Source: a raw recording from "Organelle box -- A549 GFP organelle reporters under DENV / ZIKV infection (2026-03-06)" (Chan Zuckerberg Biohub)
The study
Live A549 human lung adenocarcinoma cells, each well carrying one GFP-tagged organelle marker, were imaged in 3D every 6 h on a spinning-disk confocal. Conditions were dengue virus, Zika virus and two uninfected replicate wells. The collection lets organelle reporters and label-free images be compared across these conditions.

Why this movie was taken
It is one of nine dengue fields with this marker, not chosen for what it shows. Left panel: GFP-tagged MAP4, marking microtubules. Right: label-free phase reconstructed from brightfield, one plane, same field. Four frames, at 0, 6, 12 and 18 h after the first; filming began a few hours after virus was added, and the dose is not given. Scale 0.353 µm per pixel. GFP is a maximum projection that may not span the whole cell depth, shown at fixed contrast with gamma 0.7; the brightest parts can saturate. No channel reports which cells are infected. Cells can move, divide or detach unseen between frames. Bleaching, drift and focus are uncorrected, and fields from one well may overlap and are not independent replicates.

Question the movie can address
Do the MAP4 pattern, cell shape or cell number change over 18 h in a dengue-exposed well, and does any change differ from uninfected wells?

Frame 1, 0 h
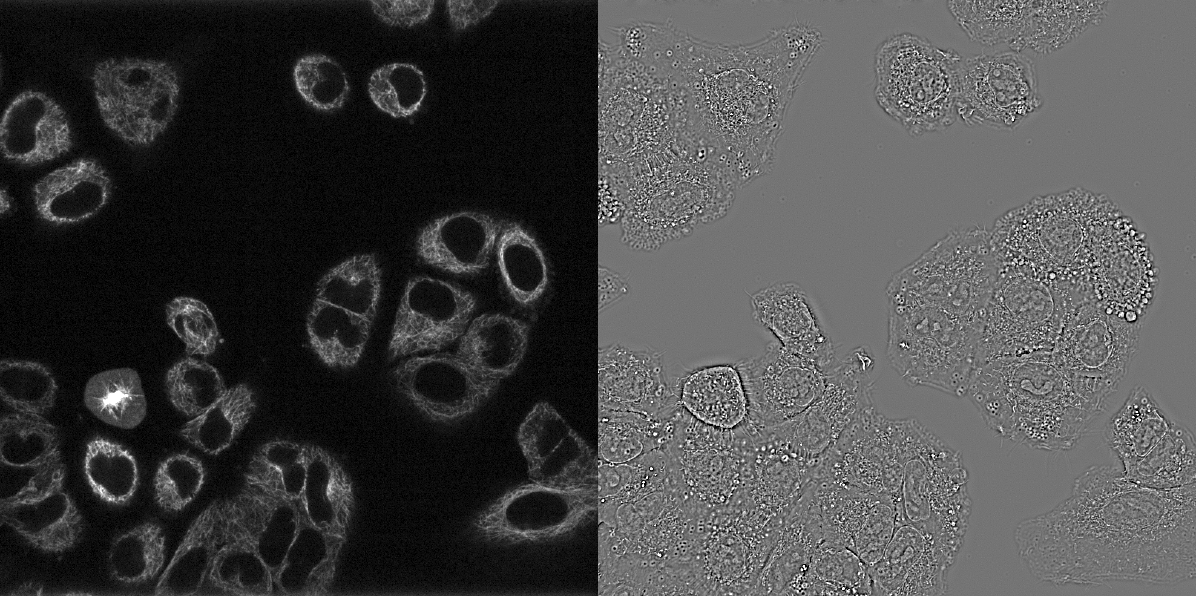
These A549 lung epithelial cells are in a dengue-exposed well a few hours after virus was added, and most hold an ordinary interphase microtubule network. MAP4 binds along microtubules and stabilises them, so its GFP tag traces the tracks that position organelles and carry vesicles. Fine filaments fill the cytoplasm and surround MAP4-free nuclei, and several cells are denser beside a nuclear indentation, probably near the centrosome and Golgi.

One rounded cell is in mitosis. It has replaced that network with a compact, intensely labelled spindle bearing radiating astral microtubules, probably in prometaphase or metaphase. Its diffuse MAP4 fits known mitotic phosphorylation, which loosens MAP4 from microtubules. At least some cells are therefore still cycling.

The cells form spread, cohesive islands with open space between them. At the free edge of the smaller island a cell already carries coarse surface blebs over a dense, intact microtubule ring, so blebbing begins before or early in this record. Phase shows thin margins extending well beyond the MAP4 signal, which covers only about half the cell footprint and may miss the lowest part of the cell, so the MAP4 outline should not be read as cell area.

Dengue replicates on ER membranes, and related Zika virus gathers microtubules in and around its replication compartment [PMC8699624]. The experiment asks whether this network, cell shape or cell number changes over 18 h. Nothing here identifies infected cells, and any virus effect will need the uninfected wells for comparison.

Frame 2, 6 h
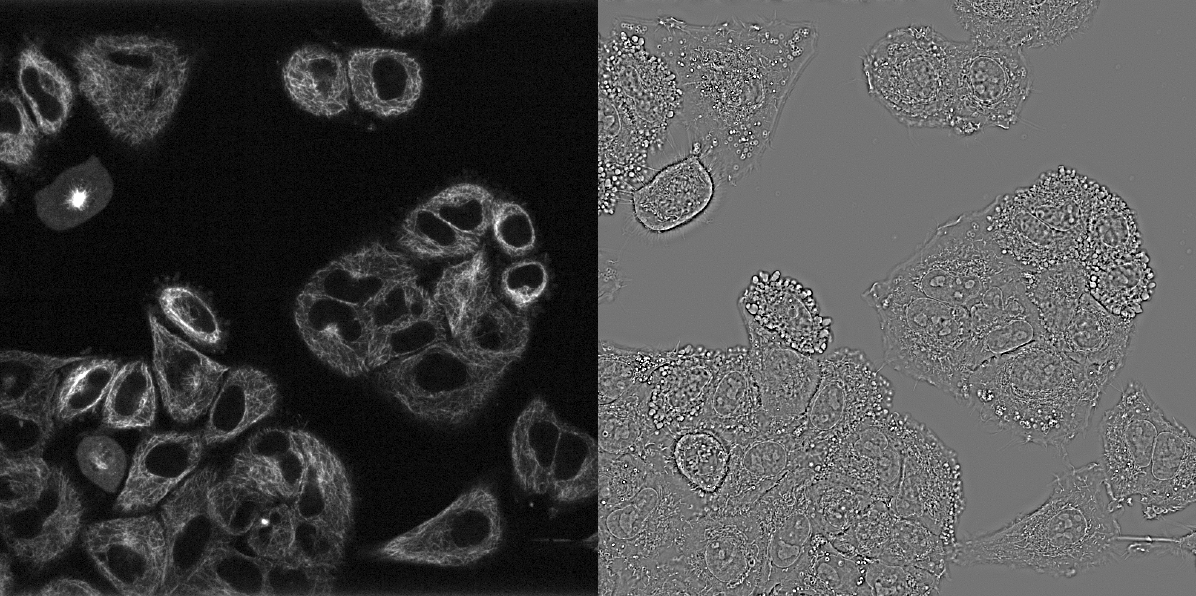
The population has kept cycling. The original spindle is gone and two adjoining interphase cells lie near its former position, plausibly its daughters, though a 6 h gap prevents tracing. Two other rounded cells now carry compact spindles in diffuse MAP4. A brilliant MAP4 spot between two neighbours in the larger, lower island is probably a midbody, the microtubule bundle left at the end of cytokinesis. The smaller island has gone from seven cells to ten or eleven, with new close pairs, consistent with about three divisions, so dengue exposure has not stopped mitosis across this field.

Bleb-like, coarsely granular surfaces, already present on the smaller island's outer edge, now cover more cells there and appear on others, including the small cell atop the larger island, which was smoother before. It keeps a dense microtubule ring around its nucleus, so its network has not collapsed. Post-mitotic respreading, stress or early death could explain the blebs; infection could too, but is not required, because cells in an uninfected well bleb as strongly at the same times.

Elsewhere, filaments reach farther outward, but this is mostly not spreading: the MAP4-covered area rises about 40% while the cell footprint in phase grows only about 6%. Uninfected wells show nearly the same mismatch, so a shift in sampled depth, or microtubules filling margins that were already spread, explains it better than a virus effect.

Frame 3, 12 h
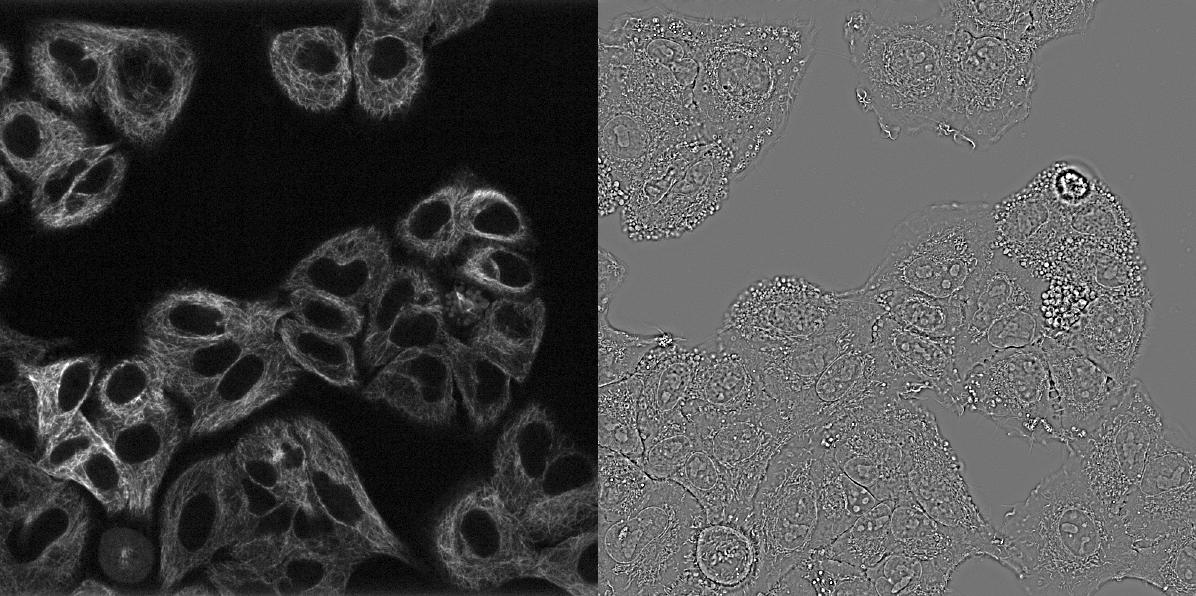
The islands are growing and joining while most cells keep an intact interphase network. Both earlier mitotic cells are gone, and paired interphase cells near their positions are plausible daughters. Another rounded cell at the base of the larger island now has diffuse MAP4 and a faint central focus, so cells are still entering mitosis. The bright midbody-like spot has also gone, as expected if abscission finished.

The small blebbed cell atop the larger island has flattened and widened and keeps an organised network, which argues against early death. Finer blebs still line its free edge, so blebbing has eased rather than ended. Its neighbours now bridge toward the smaller island, probably through spreading and migration.

The first probable deaths appear in the smaller island. In one cell MAP4 is shrunken and patchy, beneath a tight cluster of coarse blebs in phase that contain diffuse MAP4; a narrow cell with a dense, filamentous array stood there at 6 h, so it has probably begun apoptosis since. At the island's outer end, a compact round body about 12 µm across, with dense clumped contents and no distinct MAP4 signal, sits on living blebbed cells and is probably a dying or dead cell resting above them. Infection could cause either, but so could mitotic failure or ordinary culture death, and most neighbours retain organised filaments.

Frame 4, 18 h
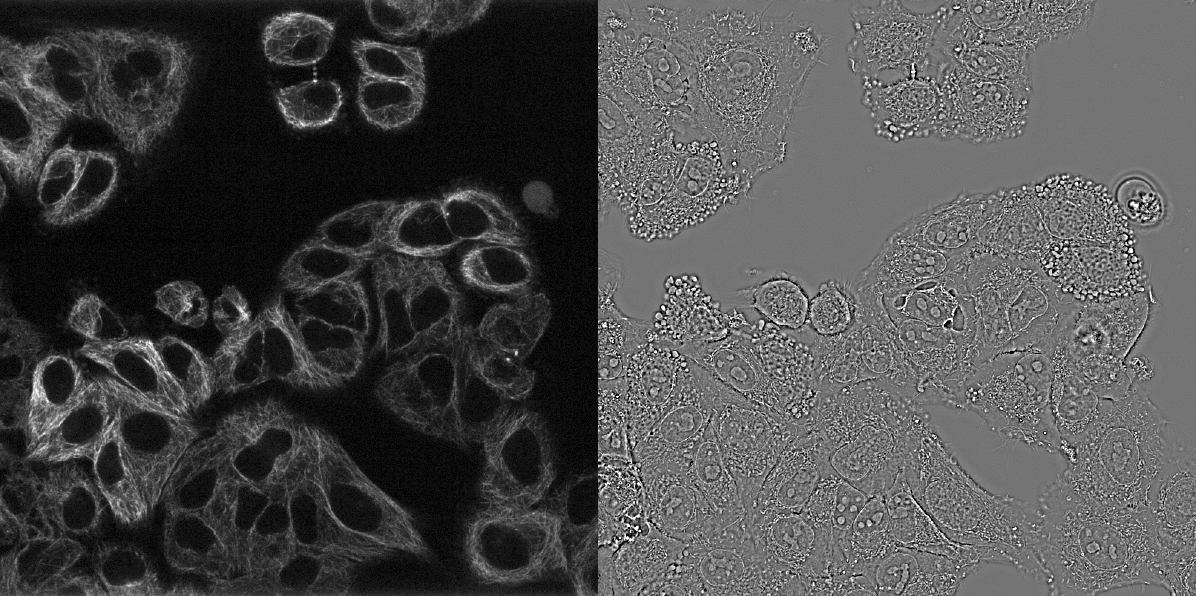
Division continues across the field, and the daughters are rebuilding interphase networks. The two neighbouring cells apart from the islands have been replaced by two close pairs, so each probably divided. A beaded MAP4 thread still joins one pair, probably the stretched microtubule bundle of an intercellular bridge awaiting abscission. In the smaller island, where one cell lay at 12 h, two dimly labelled cells now meet at a pair of bright MAP4 spots about 4 µm apart, probably the two arms of a midbody. On the larger island's upper edge, two small rounded cells sit where the blebbed, flattened cell was, plausibly its daughters; their filaments converge on bright foci, as expected when a centrosome-centred array regrows. The mitotic cell at that island's base has also gone, with interphase cells nearby.

The probably apoptotic cell's coarse bleb cluster has gone. A smaller dense clump now lies in or on an adjoining cell and may be its remains; airway epithelial cells can ingest apoptotic cells [PMC7448217], so clearance is plausible, though detachment is not excluded. Beside the same island, a round cell holds diffuse MAP4 without filaments around clumped contents in phase. It is probably dying, and probably the dense round body seen on this end of the island at 12 h.

Several strongly blebbed cells retain organised microtubules, so blebbing does not mark network collapse here. Over 18 h this field shows growth and scattered death, without widespread microtubule loss. Uninfected fields show the same growth, intercellular bridges and blebbing, so none of these can be credited to dengue.

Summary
A549 cells use microtubules to position organelles, carry cargo and, at division, build a spindle. MAP4 binds and stabilises these filaments. At 0 h most cells held an interphase network, with one rounded cell in mitosis. By 6 h that spindle was gone and two other cells had spindles; a compact MAP4 spot in the larger island was probably a midbody. At 12 h paired interphase cells lay near the earlier mitoses, another cell had rounded up at the larger island's base, and the islands were spreading and joining. By 18 h two neighbouring cells apart from the islands had become two close pairs, one still joined by a probable intercellular bridge; a probable midbody joined two cells in the smaller island, and small rounded cells elsewhere seemed to be rebuilding their arrays.

Coarse blebbing persisted along the smaller island's outer edge from 0 to 18 h and fluctuated elsewhere, often over organised filaments. At 12 h one cell with patchy MAP4 and a dense round body nearby were probably dying; at 18 h the first had gone, and the second was probably the round, filament-free cell beside the island. The population therefore kept cycling and largely retained its microtubules.

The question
This movie answers the question partly. MAP4 patterns changed mainly with the cell cycle, between spindle (0 and 6 h, faintly 12 h), probable bridge or midbody (6 and 18 h) and interphase network. Cell number rose from roughly 34 to 53 by eye, mainly through division, although migration may contribute. The cell footprint in phase grew about 20%. The MAP4-covered area grew much more, about 70%, and most of its early rise is not spreading: from 0 to 6 h it gained about 40% against 6% for the footprint. Widespread microtubule loss was not seen.

Compared with four fields from two uninfected wells, nothing here stands out. Their MAP4 area rose 32–45% from 0 to 6 h against 7–16% for footprint, cell number rose about 1.5- to 1.7-fold by eye in the two fields counted, and they too show divisions, intercellular bridges and coarse blebbing. No dengue effect is therefore detectable at this level. That does not show there is none: infected cells are unmarked, few wells and fields were compared, deaths are too few to compare, and slow effects may appear later.

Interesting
1. The two touching cells apart from the islands both appear to divide between 12 and 18 h. They could be sisters with inherited cell-cycle timing. Confidence is moderate for the divisions and low for kinship. Filming every 10 min with a nuclear marker, and comparing sisters with unrelated neighbours, would test this.

2. Strongly blebbed cells often lie at island edges and keep dense microtubules (0 to 18 h). An isolated pair in an uninfected well also blebs at all four times without losing its network, so neither infection nor imminent death is needed. Cortical contractility or weak membrane attachment could explain it. The association is fairly clear, the cause is not. Faster imaging with a myosin inhibitor and annexin V, plus viral-antigen staining, could separate contractility, death and infection.

3. Several interphase nuclei are deeply indented or lobed, some with dense MAP4 in the cleft (0 and 12 h); similar nuclei occur in uninfected wells. Microtubules or the centrosome may press on the nucleus, or mitotic errors may have misshaped it. The shapes are fairly clear, but overlapping cells could mimic some; the cause is speculative. DNA, lamin and centrosome labels in 3D, with brief microtubule depolymerisation, would test this.

